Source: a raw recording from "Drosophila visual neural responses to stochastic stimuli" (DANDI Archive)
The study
The authors image neurons of the motion-detection circuit in the optic lobe of living fruit flies during visual stimulation. They alter ion channel expression in single cell types to ask how input timing sets the speed tuning of direction-selective T4 (light edges) and T5 (dark edges) cells. T4 receives excitation from Mi1 and Tm3, and inhibition from Mi4 and CT1.

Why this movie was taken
It is one of many recordings comparing manipulated flies with controls, not chosen for its content. By its label (T4T5_GC6f_Mi1) this female is a genetic control: Mi1 driver, no manipulation. T4 and T5 express GCaMP6f (brighter when calcium rises), imaged by two-photon at 930 nm. Left: fluorescence, fixed contrast. Right: dF/F against each pixel's 25th percentile in the clip, -93.2% (black) to +684.7% (white), dim pixels damped. The clip covers 0-59.69 s in 195 frames, each averaging 4 raw frames (about 0.31 s, taking the stated 13 Hz; the header's 3 Hz is presumed an error). It is the first 780 of 11199 raw frames. Stimulus content and times, and scale, are not stored. Stripes or uniform flicker are probably stray stimulus light. Frames appear already motion-corrected; 47 strongly shifted raw frames were moved back, so black margins and jumps can occur. Bleaching is uncorrected.

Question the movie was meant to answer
In a control fly, does T4/T5 calcium fluorescence change during the session, and if so where and when?

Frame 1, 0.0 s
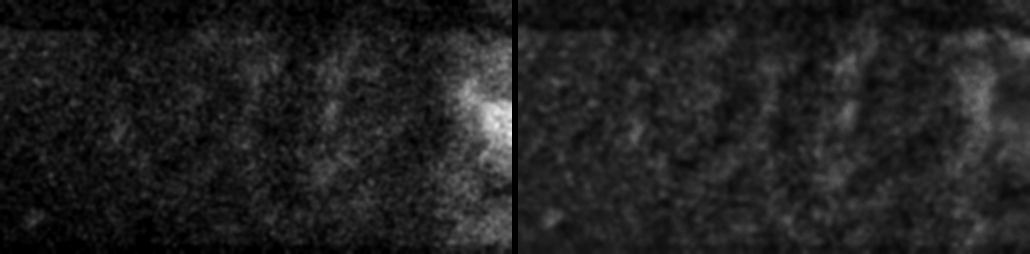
T4 and T5 neurons are the first direction-selective cells in the fly's motion pathway, and here they report their own calcium through GCaMP6f. T4 dendrites in the medulla compare signals from neighbouring points in visual space, with Mi1 and Tm3 supplying fast excitation and Mi4 and CT1 supplying inhibition. T5 does the equivalent for dark edges in the lobula. In both types, motion in the preferred direction depolarises the cell, and calcium enters through voltage-gated channels. From other work, their axons sort by preferred direction into the four layers of the lobula plate (PMC5582866), so a moving edge should light one layer and, within it, the columns viewing that edge. The study alters input timing to shift speed tuning; this fly carries the Mi1 driver alone, so its circuit should be intact.

At the start the labelled neuropil sits near its resting calcium level. Faint, elongated bands, roughly parallel to the brightest tissue, run across the field and could be layers of terminals. Their slight excess in dF/F here is probably not activity, because this frame is displaced sideways against its own baseline. The brightest tissue, at one edge of the field, has dense or high resting GCaMP rather than a strong response. The frame alone cannot separate T4 from T5.

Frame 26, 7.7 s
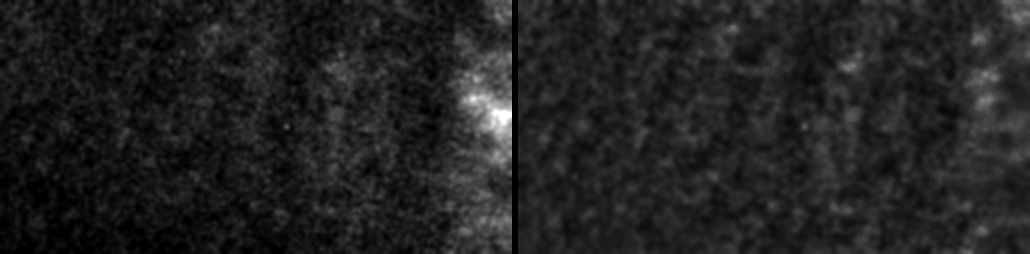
Calcium in the T4/T5 population stays close to rest, and the slow brightening of the densely labelled tissue is probably movement rather than activity. That tissue is dimmer at 1.2 to 2.5 s than at the start and brightens again from about 4 to 8 s, while spots along its margin climb in dF/F. Over the same seconds the whole labelled tissue slides sideways by about 2% of the field's width, carrying more of the dense tissue into view, and its brightness follows its position closely. GCaMP6f usually follows a single edge response within a second or so, so a gradual climb locked to position does not look like one. An isolated bright spot far from that tissue fades after about 4 s as the tissue slides, and is better explained as leaving focus than as a calcium fall.

The faint bands keep nearly constant brightness. No layer-wide response has appeared, so the resting state is well sampled before any strong drive.

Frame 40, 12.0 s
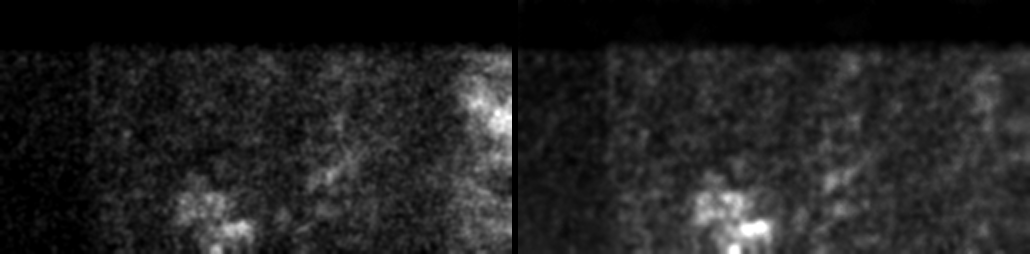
T4/T5 neurites probably begin a strong calcium response at 11.7 s, entering the imaged part of the neuropil at one end of the bands. Bright patches appear at the field border, absent at 11.4 s, and by 12.0 s they have grown and advanced inward, with a short oblique streak beside them. They lie mainly in the band farthest from the densely labelled tissue, and a weaker patch lies in a band closer to it. GCaMP6f can rise this fast, and an edge entering the view of the first columns would start a response at one end of a layer.

Empty margins open at the same moment, so movement has to be considered. But the resting bands and dense tissue keep their usual texture and places around the new patches, which argues against a new slice of brain. The margins may come from frame alignment being pulled by the bright patches.

Before this, the dense tissue dimmed abruptly at 8.6 to 9.2 s as the tissue slid back sideways, then brightened with a slow return by 11.4 s. Those shifts explain its fluctuation without shared calcium changes.

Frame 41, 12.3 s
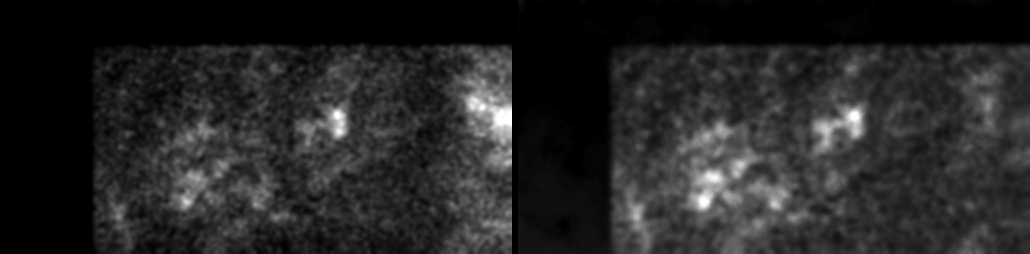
The calcium response is travelling along the T4/T5 bands, recruiting neighbouring columns in turn. The patches of 12.0 s dim behind as a looser group lights ahead of them, and a bright pair appears at a similar level in a second band nearer the densely labelled tissue. Neurites at each place stay above half of their peak for only about 0.6 s, which suits GCaMP6f in cells briefly excited as a feature passes their receptive fields. Two bands responding side by side, while the band between them rises much less, suggest that particular layers of terminals are driven.

Wide empty margins persist, yet the dense tissue and the unlit parts of the bands keep their positions relative to one another. A change of focal plane would have altered that resting texture too. Some active patches curve around a darker gap, probably active neurites around unlabelled or silent processes. The stimulus is not recorded, so a moving edge is an inference from the orderly spread.

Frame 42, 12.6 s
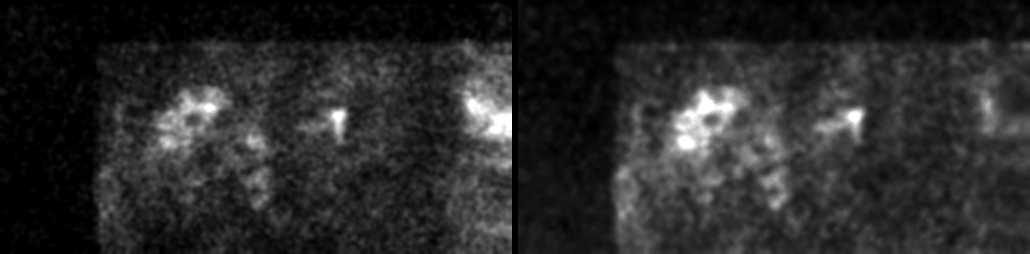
The travelling response now reaches the middle of the field, where T4/T5 neurites of the band farthest from the densely labelled tissue gain calcium strongly. This band averages about 400% dF/F here, while the next band stays near 130%, so the drive is selective for certain layers as well as for position. The loose group of 12.3 s gives way to a compact cluster farther along, and the brighter member of the pair nearer the dense tissue persists while its partner weakens. Columns excited slightly later would light as earlier ones decay, which gives both changes without any shift of tissue.

Small dark holes in the cluster are probably unlabelled or silent processes among active terminals; cell bodies are less likely within a neuropil band. Recordings of other flies in this dataset also respond strongly between about 11 and 13 s. A brain jolt in one fly would not be expected to match them, so a shared visual stimulus is the more likely cause.

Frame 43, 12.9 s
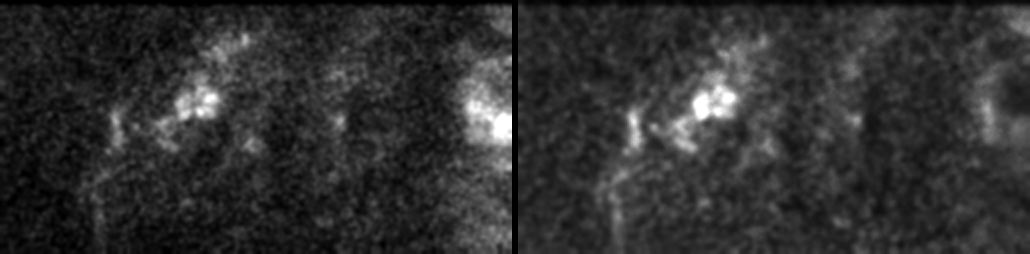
The calcium response keeps advancing along the band, and T4/T5 cells it has passed are already returning toward rest. The holed cluster of 12.6 s gives way to a tight knot of bright spots farther along, with a faint oblique trail ahead of it, and the bright spot in the band nearer the densely labelled tissue fades sharply. Loss within about 0.3 s behind the front fits GCaMP6f decay in cells that are no longer driven.

A thin, bent process lights up beyond the knot on the side away from the dense tissue. It probably belongs to active T4 or T5 neurites running to or from the terminals, since these axons and cell-body fibres leave the lobula plate through the second optic chiasm (PMC6797552). The empty margins have almost closed while the response continues, so the displaced image is not what produces it. The dense tissue brightens by about a fifth, more than its position predicts, so it may carry a weak share of the response.

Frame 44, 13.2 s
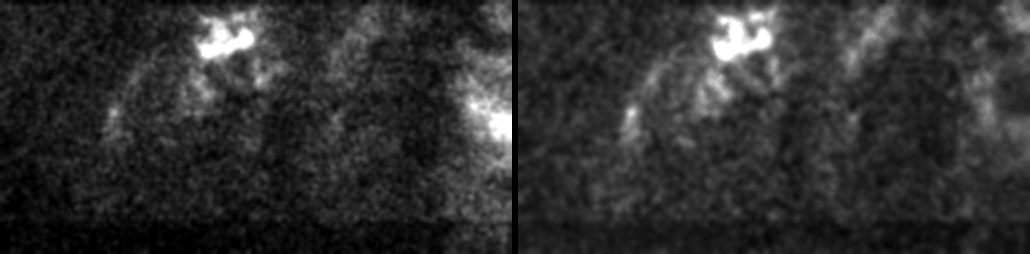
The response has moved on again to new T4/T5 columns. A larger, brighter, branched cluster lies farther along the same band, in line with the oblique trail of 12.9 s, while the knot's former place has dimmed. This is the orderly succession expected if neighbouring columns see the same feature one after another. The band between the two active ones still rises much less, so the layer preference is holding along the length of the neuropil.

Faint strands fan out from the cluster, and the bent process now forms a thin arc curving toward it. Calcium in single neurites would make such fine branches visible only while their cells are active, and the arc's approach to the cluster suggests that it carries axons or cell-body fibres of the same cells. An empty margin now opens on the opposite side of the field, the side the response has left. Margins at either side fit alignment following the bright patch better than a jolt, because the resting tissue stays in place.

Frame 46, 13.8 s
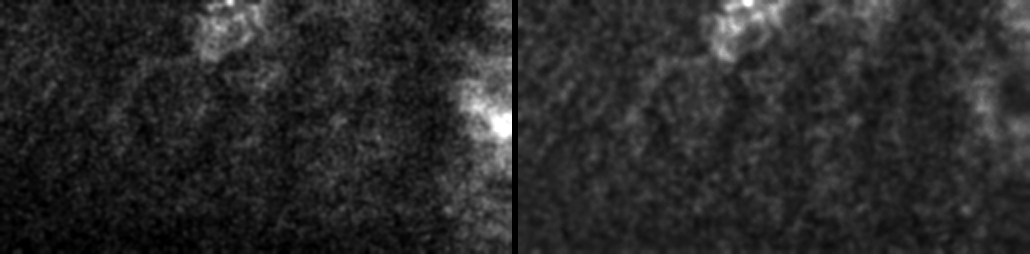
The T4/T5 response reaches the far end of the imaged bands and then dies away, completing a sweep of about 2 s across the field. At 13.5 s the cluster is still bright and broken into rounded lobes, probably swollen terminals of several columns, and the arc sharpens and runs almost to its base. By 13.8 s the cluster has faded to a weak outline at the border and the arc is barely visible. GCaMP6f can lose much of its signal in this interval, so both losses fit falling calcium as the feature leaves the columns in view.

The arc and cluster fade together, as would be expected if they are parts of the same active cells. The wide margin closes at the same time, but the unlit bands keep their texture throughout, so refocusing is the weaker explanation. The response spread in one direction, lit two bands far more than their neighbours and passed each place once. That is how a layered, retinotopic map should answer a single moving edge or bar, although the stimulus itself is not recorded.

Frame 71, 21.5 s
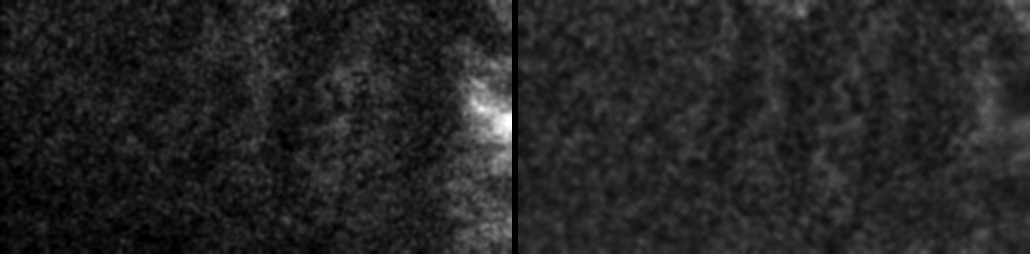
The T4/T5 population returns to resting calcium once the sweep has left the field. The last of the cluster disappears at the border by about 14.8 s, and nothing like it returns over the next six seconds. Oblique fibres on the side away from the densely labelled tissue brighten modestly at 14.2 to 15.1 s and then fade. They may be axons or cell-body fibres of columns just beyond the imaged end, activated as the response moved out of view, though this is a guess.

The dense tissue dims around 17.8 s and partly recovers by 20.3 to 21.5 s, together with the dF/F signal at its margin. The tissue slides sideways and back by about 1% of the field's width at the same times, so position explains this fluctuation better than common input. The faint bands stay near baseline, and none brightens selectively in this interval. Long silence after a brief response suggests that these cells have little ongoing activity without a moving stimulus in their preferred direction.

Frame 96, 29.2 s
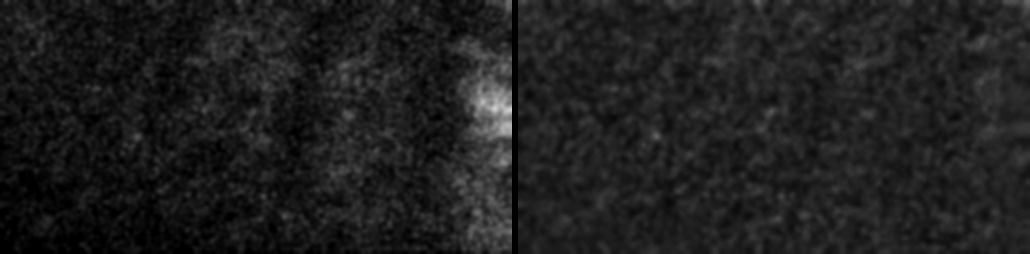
A second calcium response sweeps through the T4/T5 bands between 24.0 and 25.5 s, in the same direction as the first but weaker. Spots light up at the starting end at 24.0 s, a cluster stands farther along at 24.3 s, and the activity reaches the opposite end as a lobed patch with a tail at 25.2 to 25.5 s. It is gone by about 26 s. The band farthest from the densely labelled tissue again responds most, at about 200% dF/F where the first sweep gave 400%, and the next band hardly rises. A repeated direction choosing the same band is what a direction-selective layer should do. The weaker drive could reflect another edge polarity, contrast or speed, or adaptation.

No empty margin opens this time and the resting bands stay in place, so movement is not needed to explain the spread. Most other flies in this dataset also respond at 23.5 to 26 s.

A single spot near the border brightens from 21.5 to 22.8 s, perhaps one terminal. Its loss coincides with an abrupt sideways shift of the tissue at about 23 s, which also dims the dense tissue. By 29.2 s the population is at rest.

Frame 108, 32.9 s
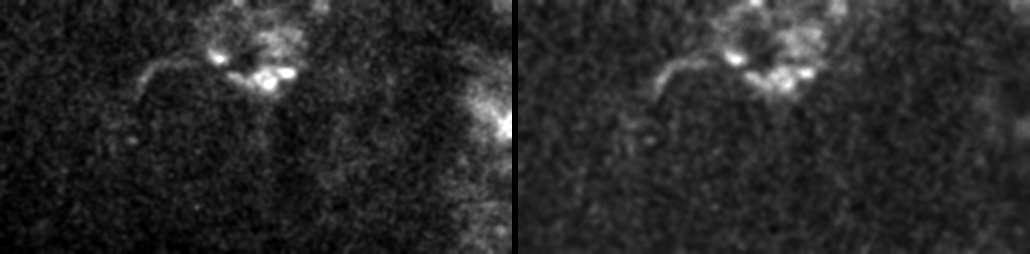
A third response enters the T4/T5 bands, this time from the end where the earlier sweeps finished. A patch appears at that border at 32.6 s, and by 32.9 s a lobed cluster around a dark gap stands out, with a bent process running up to it. The part nearer the densely labelled tissue is brightest, in a band that stayed weak during the earlier sweeps. Activity beginning at the opposite end and in a neighbouring band suggests cells tuned to the reverse direction.

The bent process resembles the arc of 13.2 to 13.5 s, when the first response was at this same end. The same or neighbouring neurites may therefore serve these columns, and they become visible only while their cells are active. About a second earlier, at 31.7 to 32.3 s, oblique fibres on the side away from the dense tissue brighten. They could serve columns just beyond this border.

The dense tissue shifts slightly from frame to frame without a surge. No margin opens, and the unlit bands keep their texture, so a calcium response is the better reading.

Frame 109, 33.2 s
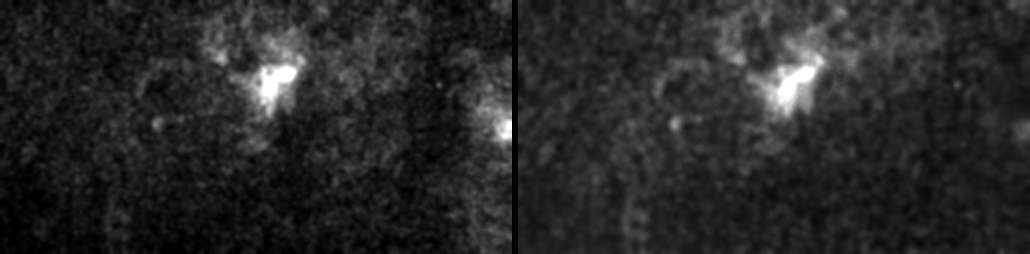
The third response advances along its band and strengthens, in the direction opposite to the first two. The separate lobes of 32.9 s give way to one bright, oblique trunk with strands splaying from its base, where T4/T5 neurites reach more than 500% dF/F. The band farther from the densely labelled tissue, which led the first two sweeps, now stays below 100% at this level. So neighbouring bands swap roles when the direction of spread reverses.

The arc fades almost completely, together with the lobe it met, as would happen if its cells are no longer driven. A small spot and a faint process emerge farther along, probably neurites of the next columns. The order of structures is the reverse of that in the first sweep because the activity passes the same stretch of neuropil the other way. A moving focal plane could also reverse the order, but it would not explain why a different band is lit or why the resting texture persists.

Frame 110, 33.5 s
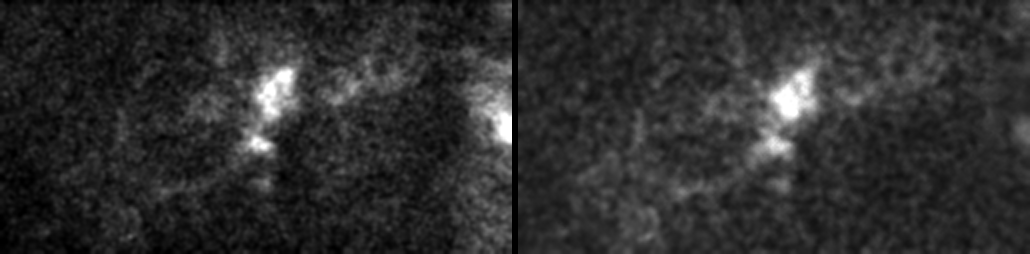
The response continues along the same band of T4/T5 neurites, and the next columns start to gain calcium ahead of it. The trunk loses its splayed strands and becomes a compact mass, and a second bright patch appears just beyond its base, joined to it by a faint bridge. Cells behind the front are decaying while those ahead rise, and the bridge is probably where neighbouring columns overlap in time.

A thin process trails obliquely from the new patch, away from the densely labelled tissue. It is likely to be an axon or cell-body fibre of the cells now active, because it appears with them. The isolated spot of 33.2 s is lost, which fits brief activity in one neurite. A hazy rise also begins in the band nearest the dense tissue, so a second layer may be joining, as a paired band did in the first sweep. The dense tissue itself brightens a little without a matching dF/F surge.

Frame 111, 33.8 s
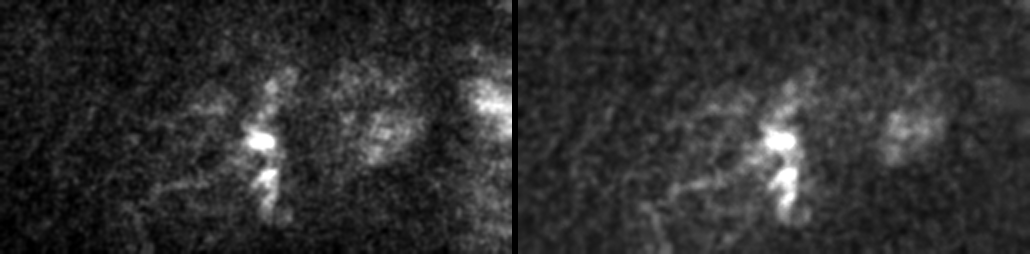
The calcium response reaches the middle of the field, where T4/T5 columns are recruited one after another along the band. The compact mass of 33.5 s thins to a weak strand, the patch beyond its base becomes brightest, and a faint spot farther along becomes a forked bright segment. This band averages about 330% dF/F at mid-field, against roughly 130% in the neighbour that led the first sweep there.

A diffuse patch grows in the band nearest the densely labelled tissue, which barely responded in the first sweep. Two alternate bands therefore respond to each direction of spread, and the pair differs between directions. Layers of terminals with opposite preferred directions would behave this way.

The thin process stays in place but sharpens into a descending branch, probably neurites filling with calcium as their columns are driven. The tissue stays in register apart from small shifts, so depth movement is not needed to explain these unequal changes. Other flies in this dataset respond at 32 to 35 s as well.

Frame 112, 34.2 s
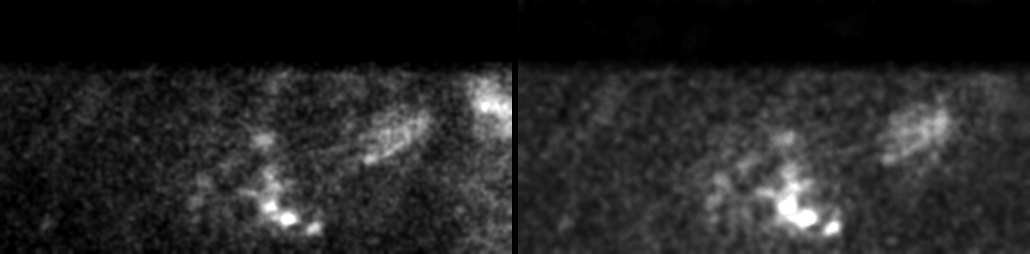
The response moves toward the far end of the T4/T5 bands, with two layers now active side by side. The patch that was brightest at 33.8 s shrinks to a faint spot, and the forked segment gives way to a beaded chain of very bright spots farther along. The beads are probably terminal swellings of newly driven columns. In the band nearest the densely labelled tissue, the diffuse patch sharpens into an oblique, finely streaked body at about 260% dF/F, as its columns reach their peak about 0.3 s after the other band at this level. A lag between layers could come from different offsets in what they see, or from different response timing.

A wide empty margin opens at the end the response has left, as it did when the first response lay at this end of the field. Alignment pulled by the bright patch explains that pattern better than a jolt, although the texture match is slightly lower here and a small true shift is possible. The dense tissue shows no surge shared by all labelled cells.

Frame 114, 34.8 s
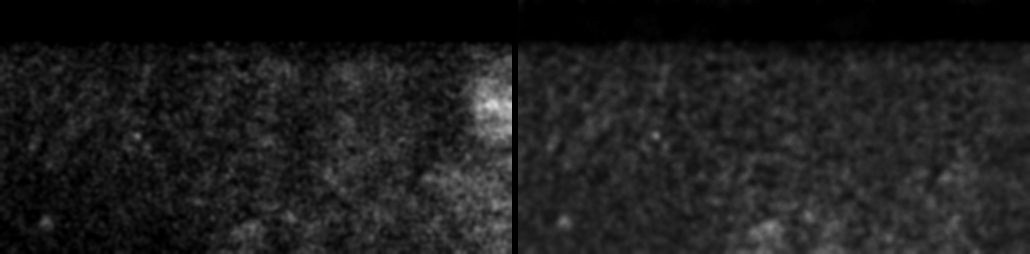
The third response reaches the far end of the T4/T5 bands and decays, after crossing the field in about 2 s. At 34.5 s only separate bright spots remain near the border, with fine processes and a curved patch around them, and by 34.8 s just a faint trace is left. GCaMP6f can lose much of its signal in this time, so the dimming fits cells returning to rest as the stimulated columns pass out of view. The fine processes seen for one frame are probably neurites of the last columns, lit briefly as they are driven.

The streaked body in the band nearest the densely labelled tissue also fades, with its remaining spots lying farther along, so both bands finish together. The empty margin has narrowed but remains, while the resting bands are in their usual places. Each band was lit once and in order from end to end, without any response in all labelled cells at the same moment.

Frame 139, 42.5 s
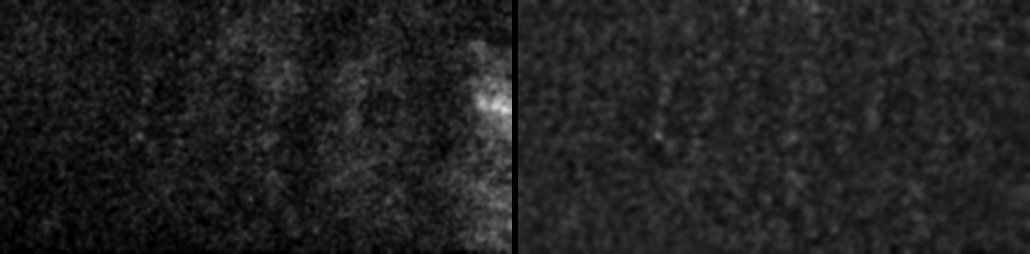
Most T4/T5 neurites stay near resting calcium after the sweep, with one modest response in fibres away from the bands. The last traces of the sweep and the empty margin are gone by 35.1 s, and no band response follows through 42.5 s.

From about 36.3 to 37.8 s, long oblique processes on the side away from the dense tissue brighten, peak near 36.9 s and fade. The rise and fall are smooth over about 1.5 s while the bands stay in place, so calcium in a few fibres is more likely than focal movement. They could be axons or cell-body fibres crossing between neuropils, as T4 and T5 both send through the second optic chiasm (PMC6797552). Some other flies in this dataset also brighten near 37 s, so a visual event may be involved, but their terminals may lie outside this field.

A small spot nearby recurs in almost the same place, flickering in brightness, which suggests a fixed neurite or terminal. The dense tissue shows no surge, and no layer-wide response appears.

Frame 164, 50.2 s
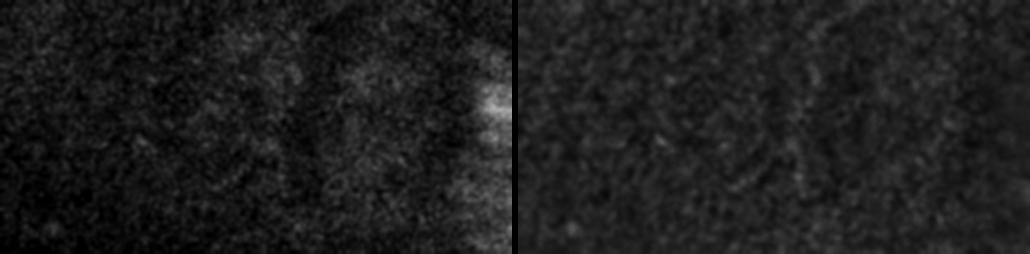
A fourth calcium response sweeps through the T4/T5 bands from 44.9 to 46.8 s, in the same direction as the third but weaker. A branched structure with a thin side process lights up at the starting border, and activity then passes along the narrow band at 45.2 to 45.8 s. The broad patch in the band nearest the densely labelled tissue follows at 46.2 s, and the last activity leaves at the opposite end by 46.8 s. At mid-field the narrow band reaches about 170% dF/F and the broad one 120%, against 330% and 260% in the third sweep. So the same two bands respond to the same direction of spread, the behaviour expected of direction-selective layers.

An empty margin opens at 46.5 s, after the response has crossed most of the field, so it cannot have caused the sweep. Some other flies in this dataset respond at 44.5 to 47 s too. The dense tissue does not surge.

The narrow band's small excess at 43.7 and 48.9 s is no larger than its ordinary fluctuation. By 50.2 s the population is again near rest, apart from faint signal in that band.

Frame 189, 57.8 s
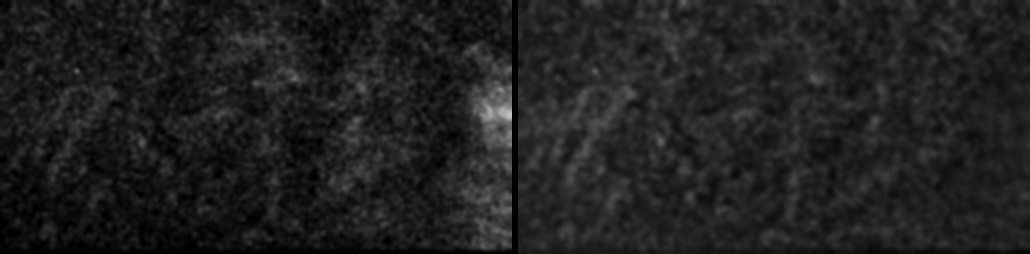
The T4/T5 bands stay near resting calcium, and a few fibres outside them become active at the end of the interval. From 57.2 s, several parallel oblique neurites brighten on the side away from the densely labelled tissue, and at 57.8 s they stand clearly above baseline. They lie close to the fibres that lit near 37 s. They rise over several frames without any change in the resting bands, so calcium entering a small set of axons or cell-body fibres is more likely than a bundle coming into focus. Some other flies in this dataset are also active around 57 s.

The narrow band returns faintly in the same place in many frames and is clearest at 56.6 s, when an oblique process strengthens and the dense tissue dims. The tissue is displaced sideways most strongly in that frame, so these changes together mark position against the baseline rather than excitation. The band is fixed neuropil with dim resting GCaMP. No sweep of activity crosses it here, and its cells appear silent between responses.

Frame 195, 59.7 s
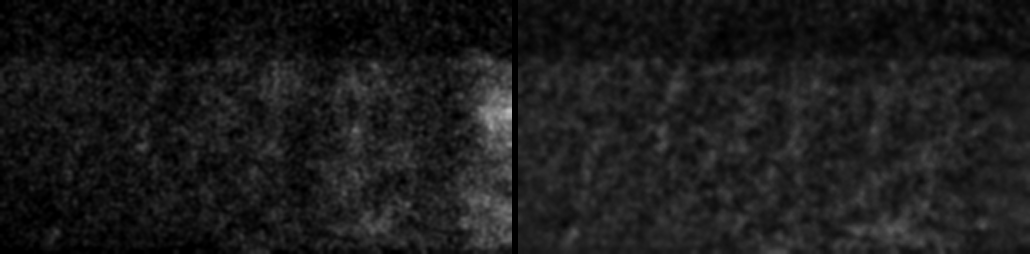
The active fibres beside the T4/T5 bands peak and decay, and a new response may be starting as the clip ends. The parallel oblique neurites are strongest at 58.2 s, when one short segment brightens, then weaken at 58.5 s and return to baseline by about 59 s. This gradual fall suits falling calcium and is slower than a change of focus need be. A small spot beside them recurs in nearly the same place, suggesting a fixed neurite or terminal.

At 59.7 s a patch in the bands near the dense tissue brightens at the border where the first two responses entered, and a nearly empty margin opens at the opposite end, as it did at 11.7 s. This resembles the opening of another sweep, and most other flies in this dataset also brighten in the last half second. One frame is too little to be sure, and movement remains possible.

Across this minute, the largest fluorescence changes were four brief sweeps of calcium through the bands, two in each direction. Different bands led the two directions. Between sweeps the population stayed close to rest.

